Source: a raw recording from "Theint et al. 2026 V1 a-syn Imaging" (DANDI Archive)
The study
Lewy body dementias involve alpha-synuclein aggregates in cortical neurons and impaired visual perception. Thy1-jRGECO1a mice received alpha-synuclein pre-formed fibrils, which seed aggregates, or a control solution in primary visual cortex (V1), and were imaged awake through a cranial window over the following months to ask how the pathology affects spontaneous and visually evoked activity.

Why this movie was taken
It is one of many recordings, not chosen for what it shows. Mouse 899, awake and head-fixed, 6 months after injection; treatment is not stated. Two-photon imaging of upper-layer V1. jRGECO1a brightens when neurons and their processes fire; it does not report aggregates. Left: fluorescence. Right: rise above baseline (dF/F against each pixel's 30th percentile, black 0%, white +73%), same field; faint flickering grain is photon noise. By protocol, gratings drifting in one of 8 directions appeared for 1 s, then 3 s of gray screen; onsets and directions are not in the file. 150 frames, 0 to 59.6 s, each averaging 4 raw frames (10 Hz), so about 0.4 s apart; 1.1 µm per pixel. Frames are rigidly aligned; motion in depth remains and bleaching is uncorrected.

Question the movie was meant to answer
Which cells or processes change in brightness while gratings are shown, when, and how strongly?

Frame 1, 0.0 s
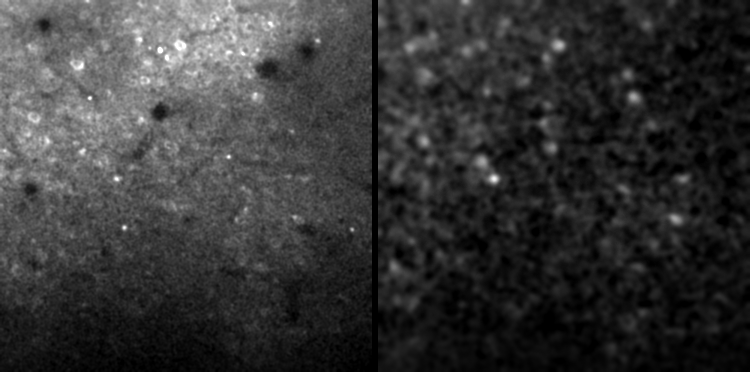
Upper-layer V1 is moderately active here: scattered neurons or processes stand well above their own baseline, and the well-lit neuropil around them sits roughly 10% above its resting level. Thy1 drives jRGECO1a mainly in excitatory pyramidal neurons [PMC6181368]. Spikes open voltage-gated calcium channels, and the calcium that enters brightens the sensor and clears over hundreds of milliseconds, so each 0.4 s frame sums recent firing. Ring-shaped cells are somata whose sensor is largely kept out of the nucleus. The haze around them is neuropil, and the round dark gaps are probably blood vessels, which lack sensor.

Several dF/F spots match structures in the fluorescence view, including a ring-shaped soma near the top and a compact spot left of centre, the strongest here. That spot is small enough to be a dendrite in cross-section rather than a soma. The dim lower field gives little signal, so its quiet cannot be read as silence.

In mouse V1, neurons preferring different orientations are largely intermingled, with only weak local clustering [PMC4974656], so a grating should recruit a scattered subset plus shared neuropil input. The experiment asks whether synuclein pathology alters such responses, but this mouse's treatment is unknown. One frame cannot separate evoked from spontaneous firing; brightening that recurs about every 4 s would favour visual drive.

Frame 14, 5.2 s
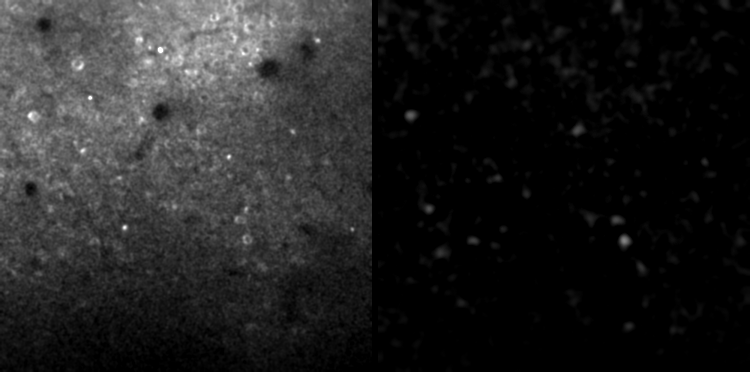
The network goes through one shared wave of activity and then falls quiet. Between 1.6 and 2.4 s neuropil brightens across the well-lit tissue, stays about 15% above baseline to 3.6 s, and is almost all near or below baseline now. Synchronous input to many dendrites and axons would do this, from a grating or from a shift in arousal. Fixed bright puncta keep their contrast throughout, so depth movement or changing illumination probably adds little.

Individual neurons fire on their own schedules. Two somata on the left are strong at 0.4 s and largely gone by 1.2 s. A ring-shaped soma right of centre in the lower half fires strongly from 2.0 s with an overlapping neighbour, and is still the clearest active cell now. This sensor's signal halves in well under 0.5 s in V1 [PMC6181368, PMC4846379], so it probably kept firing. Another soma, nearer the centre, steps up at 3.6 s, stays strong to 4.8 s and is nearly back to baseline now, while a third on the left is now raised.

The compact spot that led at 0.0 s was gone by 0.8 s, which fits a brief transient. The wave lasts about 2 s, longer than a grating. If gratings drive the wave, another is due near 6 s; if they drive the sharper somatic onset at 3.6 s, the next is due near 7.6 s.

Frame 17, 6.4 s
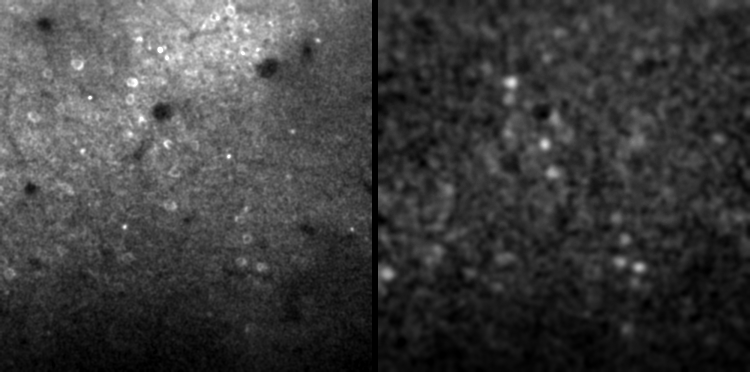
V1 is entering a second shared wave of activity, with different somata recruited on top of it. From the lull at 5.2 s, neuropil rises step by step to 6.4 s, about 4 s after the first wave. One interval does not establish visual pacing: this mouse, recorded in front of a black screen, shows neuropil waves of similar size, so a shared wave can arise without gratings. Two blood vessels stay dark in dF/F while the tissue around them brightens, so a simple change in illumination is unlikely.

A soma up and left of the central vessel rises weakly at 5.6 s with two neighbours, then strongly at 6.0 and 6.4 s, so it probably fires a burst. Two cells below that vessel and a pair low on the right are clearly up by 6.4 s. The new cells may share input or tuning, though some rings only now came into view, so slight depth movement may contribute.

The lower-right soma that outlasted the first wave brightened again at 5.6 s before fading, so it probably fired again.

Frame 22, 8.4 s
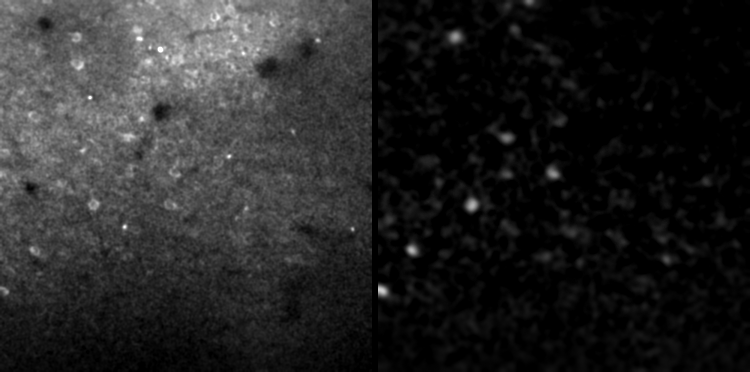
The second wave peaks and collapses while a small group of neurons switches on together. Neuropil stays about 15 to 19% above baseline from 6.4 to 7.6 s, falls to about 6% at 8.0 s and is at baseline by 8.4 s. Like the first wave, it outlasts a 1 s grating, so lingering or spontaneous network activity probably carries part of it.

The active cells turn over within the wave. A cell just below the upper-right vessel rises at 6.8 s, is strongest at 7.2 and 7.6 s, and is gone by 8.4 s. One left of centre jumps at 7.6 s and fades over two frames, as a brief burst would. The soma below the central vessel, active at 6.4 s, drops out and returns at 8.0 s, so it probably fired again.

As neuropil falls, a soma left of centre in the lower half, two at the lower left and one toward the upper left rise between 7.6 and 8.0 s and are still raised now. They start about 4 s after the soma near the centre stepped up at 3.6 s. A grating onset recruiting cells that share a preferred direction could explain this, although spontaneous firing remains possible. On this timing, the next set is due near 11.6 to 12.0 s.

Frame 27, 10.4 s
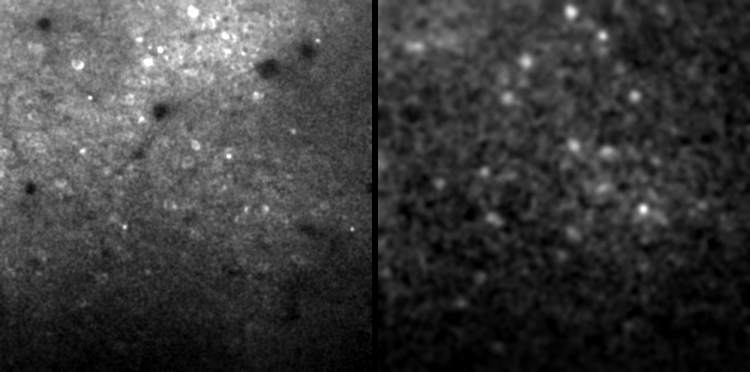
V1 enters a third shared wave and recruits a largely different set of neurons from those just active. Neuropil brightens at 10.0 s and more strongly at 10.4 s, about 4 s after the second wave's rise but only about 2 s after a group of somata started together at 7.6 to 8.0 s. A smaller rise at 9.2 s collapses by 9.6 s. Broad neuropil activity therefore does not keep one clean rhythm, and arousal or spontaneous network input could drive it as well as gratings.

The firing that began near 8 s dies out first: the lower-left soma peaks at 8.8 s, fades at 9.2 s and is near baseline by 9.6 s, as calcium clears after a burst. A soma right of centre in the lower half and one near the top lead at 10.0 s. By 10.4 s several more join, including cells above the central vessel and a bright soma at the top edge. Shared spontaneous input or common tuning could select this group; one occurrence cannot separate them.

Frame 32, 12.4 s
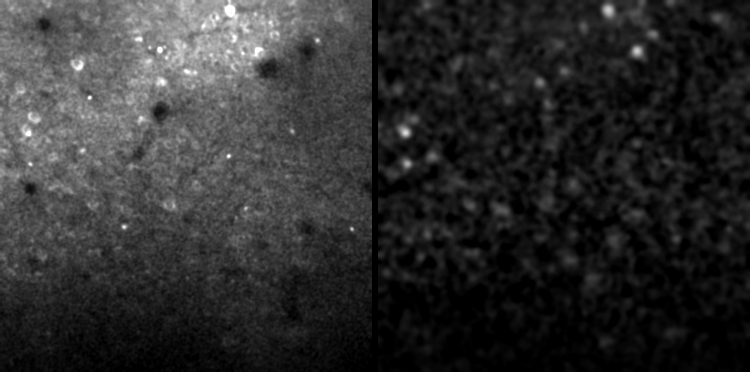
The third wave comes in two surges, at 10.8 and 12.0 s, and different neurons lead each phase before V1 falls quiet at 12.4 s. Neuropil and many scattered somata peak together at 10.8 s, led by a soma right of and below the central vessel that fades over the next two frames. As neuropil drops at 11.2 s, an adjacent pair above and left of that vessel lights up with a lower-right soma, and all three fade within about 0.8 s, as brief bursts would.

Neuropil recovers by 12.0 s, when two ring-shaped somata on the left brighten together with a soma near the upper-right vessel and several others. One of the left pair outlasts the collapse, probably through continued firing.

The second surge fits a grating onset better than the first. It comes 4 s after a group of somata started together at 7.6 to 8.0 s and 8 s after the onset at 3.6 s. Two of its members, left of centre in the lower half and below the central vessel, were also active in the 8 s group. The 10.8 s surge falls between those onsets, so arousal or recurrent activity is more likely there. Without stimulus times, this remains an inference.

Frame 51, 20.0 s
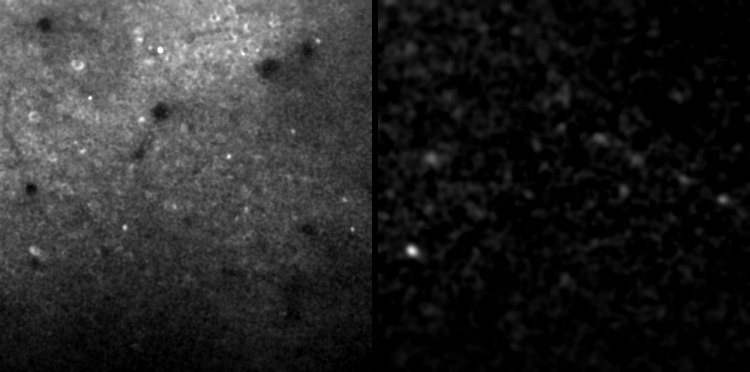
V1 keeps alternating between shared activity and quiet, while only a few neurons start at the times when gratings seem due. Neuropil is raised from 12.8 to 13.6 s, lowest at 15.2 s, high again from 18.0 to 19.6 s, and falls at 20.0 s. These broad rises are not 4 s apart, so arousal or spontaneous network activity probably shapes them. At 16.0 s, near an expected onset, only a few cells near the left edges rise weakly; if a grating appeared then, it drove few visible neurons.

The left-side pair switches partners: the lower soma is active at 12.4 s, then its upper neighbour shines strongly from 13.2 to 14.0 s. At the lower right, two overlapping neurons take turns. A compact cell fires from 13.2 to 14.0 s, the ring-shaped soma beside it at 17.2 to 17.6 s in otherwise quiet tissue, and the compact cell again at 18.0 to 18.4 s. Their firing keeps its own timing, which favours spontaneous activity.

A lower-left soma switches on at 19.6 s and stays bright as neuropil falls at 20.0 s. It also fired from 7.6 to 9.2 s, 12 s or three grating intervals earlier, so a response to a grating onset is plausible.

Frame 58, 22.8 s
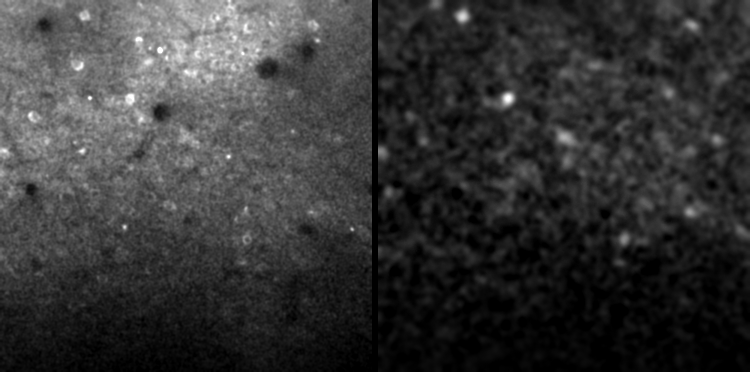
V1 rises out of a lull into another shared wave, but this time a few neurons fire far more strongly than the population around them. Neuropil is near baseline at 20.4 s, stirs at 20.8 s and is up about 10% by 21.6 s. This begins between the somatic onset at 19.6 s and the next one expected near 23.6 s, so arousal or spontaneous activity explains it better than a grating onset.

A soma above and left of the central vessel and a ring-shaped one right of centre in the lower half lead from 21.6 s. The lower cell fades sharply by 22.8 s, while its partner stays bright for over a second, so it probably kept firing. The same two were active together at about 2 and 11.2 s. Those intervals are not multiples of 4 s, which suggests shared network input rather than common tuning to a grating.

The lower-left soma clears between 20.8 and 21.6 s. A cell above the upper-right vessels stays raised from 21.6 s, and by 22.8 s a cell near the top left and another right of and below the central vessel join, as neuropil strengthens toward the upper right.

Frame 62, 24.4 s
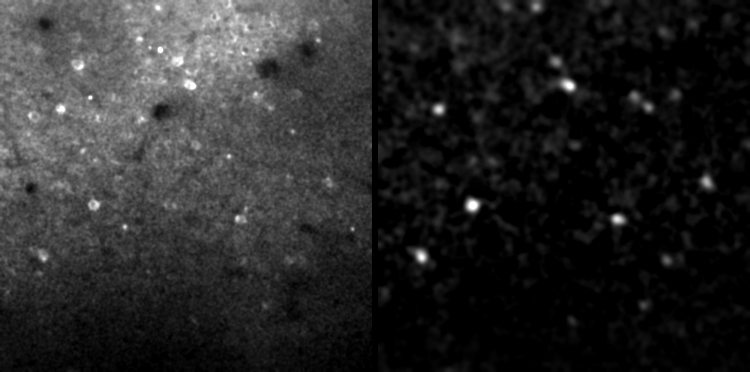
V1 recruits its most tightly grouped set of neurons so far, then shared activity collapses while those cells stay bright. The soma above and left of the central vessel and its partner near the top left are largely clear by 23.2 s, ending the earlier burst. At 23.6 s a soma above and right of that vessel and a ring-shaped one left of centre in the lower half brighten. By 24.0 s many others join, including a close neighbour of the first, a lower-right soma, a lower-left soma, one at the far right and a cluster below the upper-right vessel.

The group starts 4 s after the lower-left soma's onset at 19.6 s, 12 s after the surge at 12.0 s and 16 s after the somatic group at 8.0 s, so a grating onset is its likeliest cause. Several members also fired at 7.6 to 8.4 s. If the eight directions run in order, 16 s later would bring the opposite direction of the same orientation, which could recruit orientation-tuned cells twice; the order is unknown.

At 24.4 s the strongest somata persist, probably through continued firing. Neuropil falls from about 18% to 2% above baseline within one frame. Bright tissue loses about four times as much signal as the dim lower field and fixed bright puncta keep theirs, which argues against stray light or a laser change; an abrupt end of shared input with fast calcium clearance can explain most of it.

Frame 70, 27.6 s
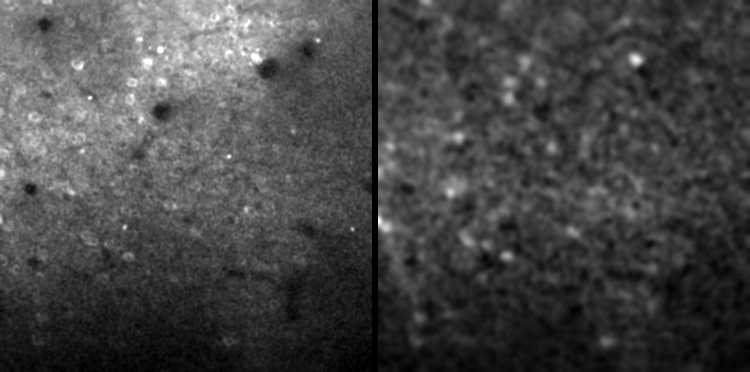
V1 goes nearly silent for about two seconds, then re-engages abruptly with a different set of neurons. The grouped somata dim by 24.8 s and are back near baseline by 25.6 s, as calcium clears once a burst ends. A soma beside the upper-right vessel and a few left-side cells rise briefly at 24.8 s, so firing is handed on rather than stopping all at once.

One soma just below the centre fires alone at 26.0 s and has almost faded by 26.4 s, when nearly the whole field is at or below baseline. With the last grouped onset at 23.6 to 24.0 s, this lull falls where gray screen would be expected, so it fits visual pacing.

At 27.6 s neuropil jumps within one frame from about 3 to 20% above baseline, 4 s after that onset. A soma above the upper-right vessel is active with a cluster above and left of the central vessel and several left-side cells. A grating onset probably recruits them, perhaps amplified by arousal. Some rings newly visible in the dim lower field could reflect slight depth movement, but the shared jump is too large and too widespread to rest on that alone.

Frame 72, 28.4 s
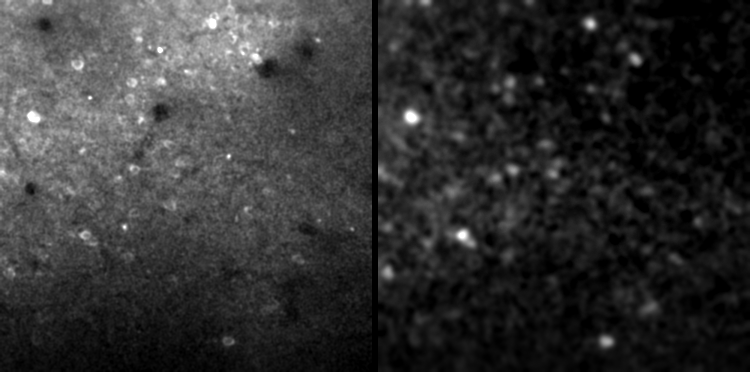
V1 shifts from broad activity to strong firing in a few neurons. Neuropil drops from about 20% above baseline at 27.6 s to 14% at 28.0 s and 5 to 10% by 28.4 s. Meanwhile a left-side soma, a faint ring at 27.6 s, jumps within one frame to the strongest signal here and stays there. Its ring was already in view, so a depth shift alone is an unlikely cause; a burst is more likely.

Other neurons keep their own timing. The soma above the upper-right vessel, the lower cell of a pair above and left of the central vessel, and one near the lower-left edge peak at 28.0 s and then fade. A ring-shaped soma left of centre in the lower half and another near the bottom strengthen through 28.4 s, when one near the top joins.

The cells that start at 27.6 to 28.0 s do so 4 s after the grouped onset at 23.6 to 24.0 s, so grating drive is plausible for them. The set differs from that group, as a new direction would predict. The soma that joins late, at 28.4 s, is less clearly tied to an onset.

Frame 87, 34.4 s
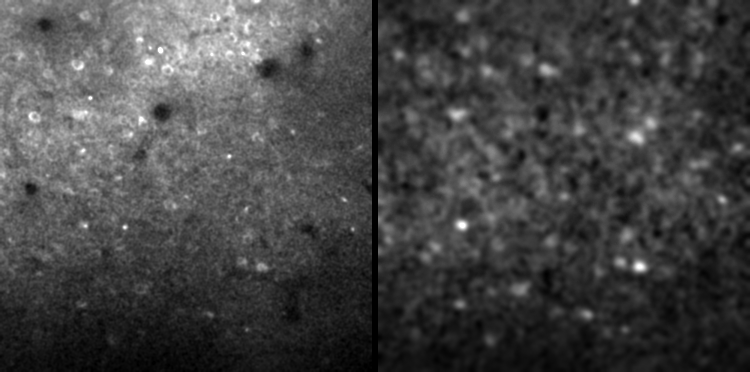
V1 falls almost silent at 29.6, 30.8 and 32.0 to 32.4 s, re-engaging with different neurons between lulls. The left-side soma's burst ends first: by 29.6 s it is back to a dim ring as calcium clears, and only a soma near the top stays clearly raised. A modest neuropil rise at 30.4 s collapses within one frame, yet the right member of a lower-right pair fires at 30.8 s and again at 31.6 s. At 31.2 s, a neighbour below that left-side soma fires with one right of centre, and both are gone by 32.4 s.

After a brief neuropil stir at 32.8 s that fades by 33.6 s, V1 rises broadly by 34.4 s and many cells join, including two right of the central vessel and the lower-right pair. The left member of that pair led at 30.4 s; now the right one does, so they may share input but fire differently.

Grouped somatic onsets near 8, 12, 24 and 28 s predict one near 32 s, but only a few weak cells are raised then, one of them a lower-right cell also active at 0.0 s. The stronger rises at 30.4 and 34.4 s fall about 2 s away from that timing, so they are probably spontaneous or arousal-related.

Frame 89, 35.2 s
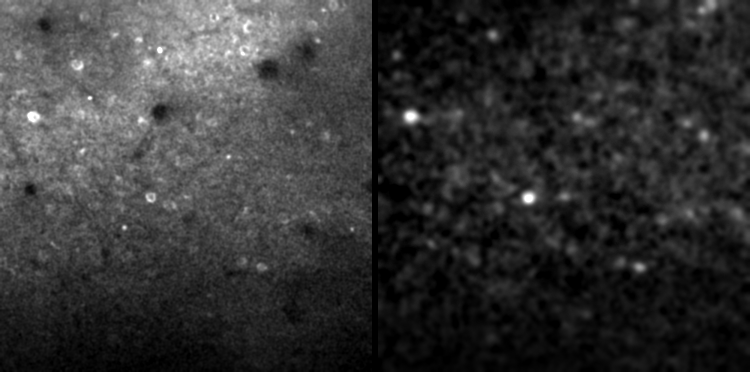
V1's broad activity subsides over two frames, and two neurons then fire strongly on their own. Neuropil falls from about 20% above baseline at 34.4 s to 13% at 34.8 s and 11% at 35.2 s. Most of the somata active at 34.4 s fade with it, including one of the two right of the central vessel, while the other stays weakly raised at 34.8 s; a compact source at lower left fades over two frames. At 35.2 s a left-side soma and a ring-shaped one left of and just below the centre jump together to the strongest signals here.

The left-side soma's ring was already visible and unlit at 34.4 and 34.8 s, so its jump is probably a real burst. The other soma was also active at 30.4 s, but its ring is hardly visible between bursts, so slight depth movement could contribute there.

The lower-right pair dims but stays raised, probably through continued firing. The two bursts come just before the next onset expected near 35.6 to 36.0 s, so spontaneous firing is at least as likely as a grating response; one shared onset cannot show common tuning.

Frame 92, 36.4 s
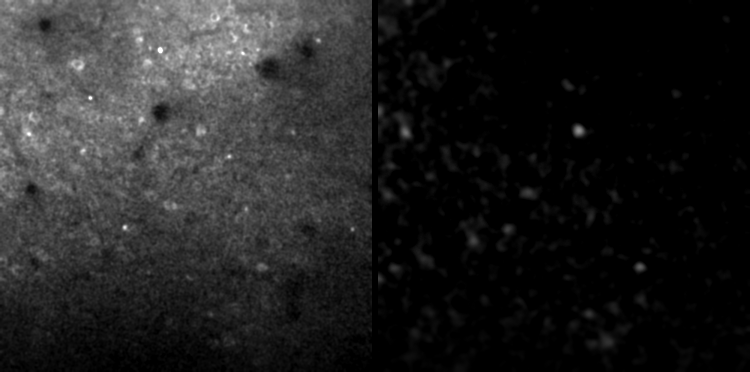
V1 hands its firing from one pair of neurons to another as shared activity drains away. The left-side soma and the ring-shaped one left of centre lose most of their signal by 35.6 s, so their bursts were brief. The left-side soma's ring remains visible as it dims, consistent with calcium clearance.

Meanwhile a soma right of the central vessel rises at 35.6 s, stays strong at 36.0 s and is the clearest active cell at 36.4 s. The same soma fired from 3.6 to 4.8 s, 32 s earlier. Eight directions at 4 s each take 32 s, so a fixed sequence would now return to the same direction; a tuned visual response is therefore a good explanation. The neighbour below the left-side soma, weakly raised near 4.4 s, is weakly raised again at 36.4 s. The right member of the lower-right pair stays strong at 35.6 to 36.0 s before weakening, so it probably fired again.

Neuropil falls first toward the upper right, then almost everywhere by 36.4 s. The shared activity ends while the onset-linked soma is still firing, so neuropil waves and visually driven somata need not rise and fall together.

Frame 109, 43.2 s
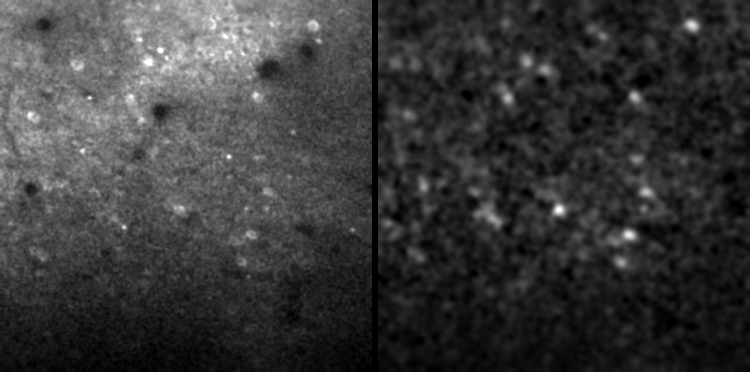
V1 falls quiet, replays a group of neurons seen earlier, then re-engages broadly. By 37.6 s the soma right of the central vessel has cleared its calcium and almost no cell stands out. Neuropil stays near baseline through 39.6 s.

From 39.6 s a lower-left soma is active, and at 40.0 s one left of centre in the lower half and one below the central vessel join. These, with more cells near the lower-left edge, are strongest at 40.4 s, already weaker at 40.8 s and near baseline by 42.0 s. This is largely the group that fired together at 8.0 to 8.4 s, exactly 32 s earlier. Eight directions at 4 s each would bring the same grating back after 32 s, so direction-tuned visual drive is now the best explanation for this group. Neuropil is nearly silent during most of it, so visually driven cells can fire without a strong shared wave.

By 43.2 s neuropil is broadly raised and many somata join, led by one just below the centre and others lower right. This starts slightly before the next onset expected near 43.6 s. A soma above the upper-right vessels is active at 38.8 to 39.6 s, silent from 40.0 to 41.2 s, and active again from 41.6 s, strongest at 43.2 s, so it follows neither the group nor the 4 s spacing.

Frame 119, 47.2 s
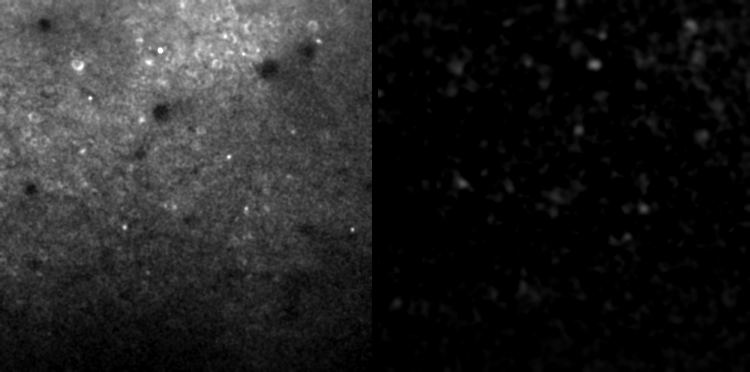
V1 recruits two successive groups of neurons, then falls almost silent. As neuropil brightens further to about 20% at 44.0 s, the somata that led at 43.2 s fade. The left-side soma and its lower neighbour light up together with cells beside the upper-right vessel and one below and left of the central vessel. The left pair stays strong at 44.4 s, when a soma above and left of that vessel joins, then fades by 45.2 s as neuropil collapses.

The left pair and a soma beside the upper-right vessel also brightened together at 12.0 s, 32 s earlier. As with the groups at 8 and 40 s, a fixed sequence of eight directions would bring back the same grating, so these cells probably respond to it. Both left-side somata also fire at other times, so the grating is not their only drive.

In quieter tissue, a lower-right soma and one near the top are raised together from 44.8 to 46.4 s, as at 10.0 s. By 46.4 s a tight cluster near the lower-left vessel joins with modest neuropil. This falls between the onsets expected near 43.6 and 47.6 s, so common spontaneous input fits better than a grating onset. By 47.2 s both groups have dimmed and neuropil is back at or below baseline.

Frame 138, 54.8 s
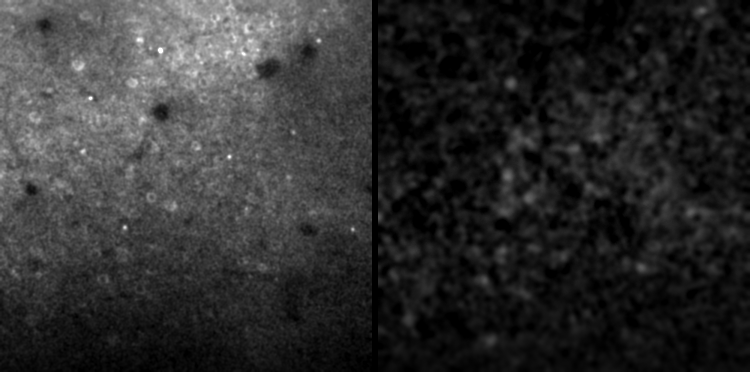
V1 alternates between shared activity and near silence, while a few neurons repeat what they did 32 s earlier. At 48.4 s a soma near the lower-left edge and a lower-right one are raised; both were weakly active at 16.0 to 16.4 s. By 49.6 s neuropil is broadly up and many somata join, led by two in the lower half and the left-side soma. From 50.8 to 51.2 s almost everything is at or below baseline. The fall spans about a second, long enough for calcium clearance once shared input stops.

Neuropil recovers modestly from 51.6 to 52.4 s. A lower-left soma stands out at 52.4 s with cells right of centre, and it and at least two of them were also active at 20.0 s, again 32 s earlier. This is consistent with the same grating direction returning and driving the same few cells.

A soma just below the upper-right vessel, active at 49.6 s, lights up again at 53.6 s and is near baseline at 54.8 s. That 4 s spacing is off the timing of the repeating groups, so it is probably spontaneous. At 54.8 s central neuropil rises while few visible cells fire hard, slightly before the next onset expected near 55.6 s, suggesting shared input that is not clearly stimulus-locked.

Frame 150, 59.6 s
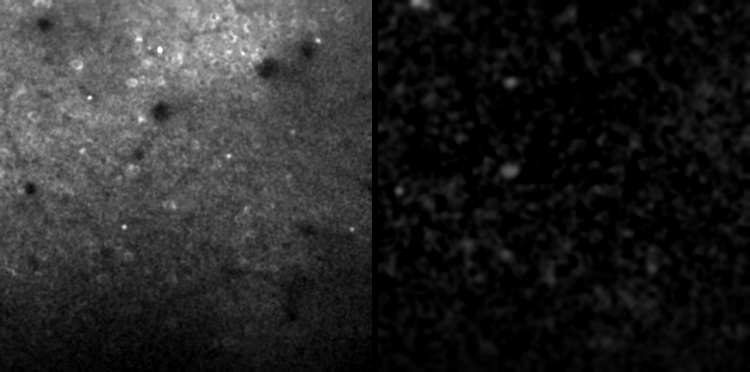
V1 fires in one last strong, grouped burst and then returns to near silence. At 55.6 s neuropil peaks, and somata above and right of the central vessel, just below the upper-right vessel and left of centre in the lower half brighten strongly, joined by 56.0 s by lower-left and right-side cells. They match most of the group at 23.6 to 24.4 s, 32 s earlier, down to the cells that persist at the end. This is the clearest repeat in the movie, and eight directions at 4 s each would explain it: the same grating probably recruits the same tuned cells.

By 56.4 s neuropil is below baseline almost everywhere, yet two of these somata stay bright and lower-left, left-side and far-right members still stand out. The loss is larger in bright tissue than in the dim field and fixed puncta keep their contrast, so stray light or a laser change does not fit; shared input has probably ended while these cells keep firing. Nearly all clear by 57.2 s.

A soma at the top edge fires alone at 56.8 s. Neuropil stirs weakly at 58.0 s, between expected onsets. At 59.6 s, when one is due, two somata above and below the left side of the central vessel and one at the top edge are weakly active; these were raised at 27.6 to 28.4 s, so another repeat may be starting. No stimulus times are recorded, so visual drive remains an inference, but a strong one for the repeating groups.

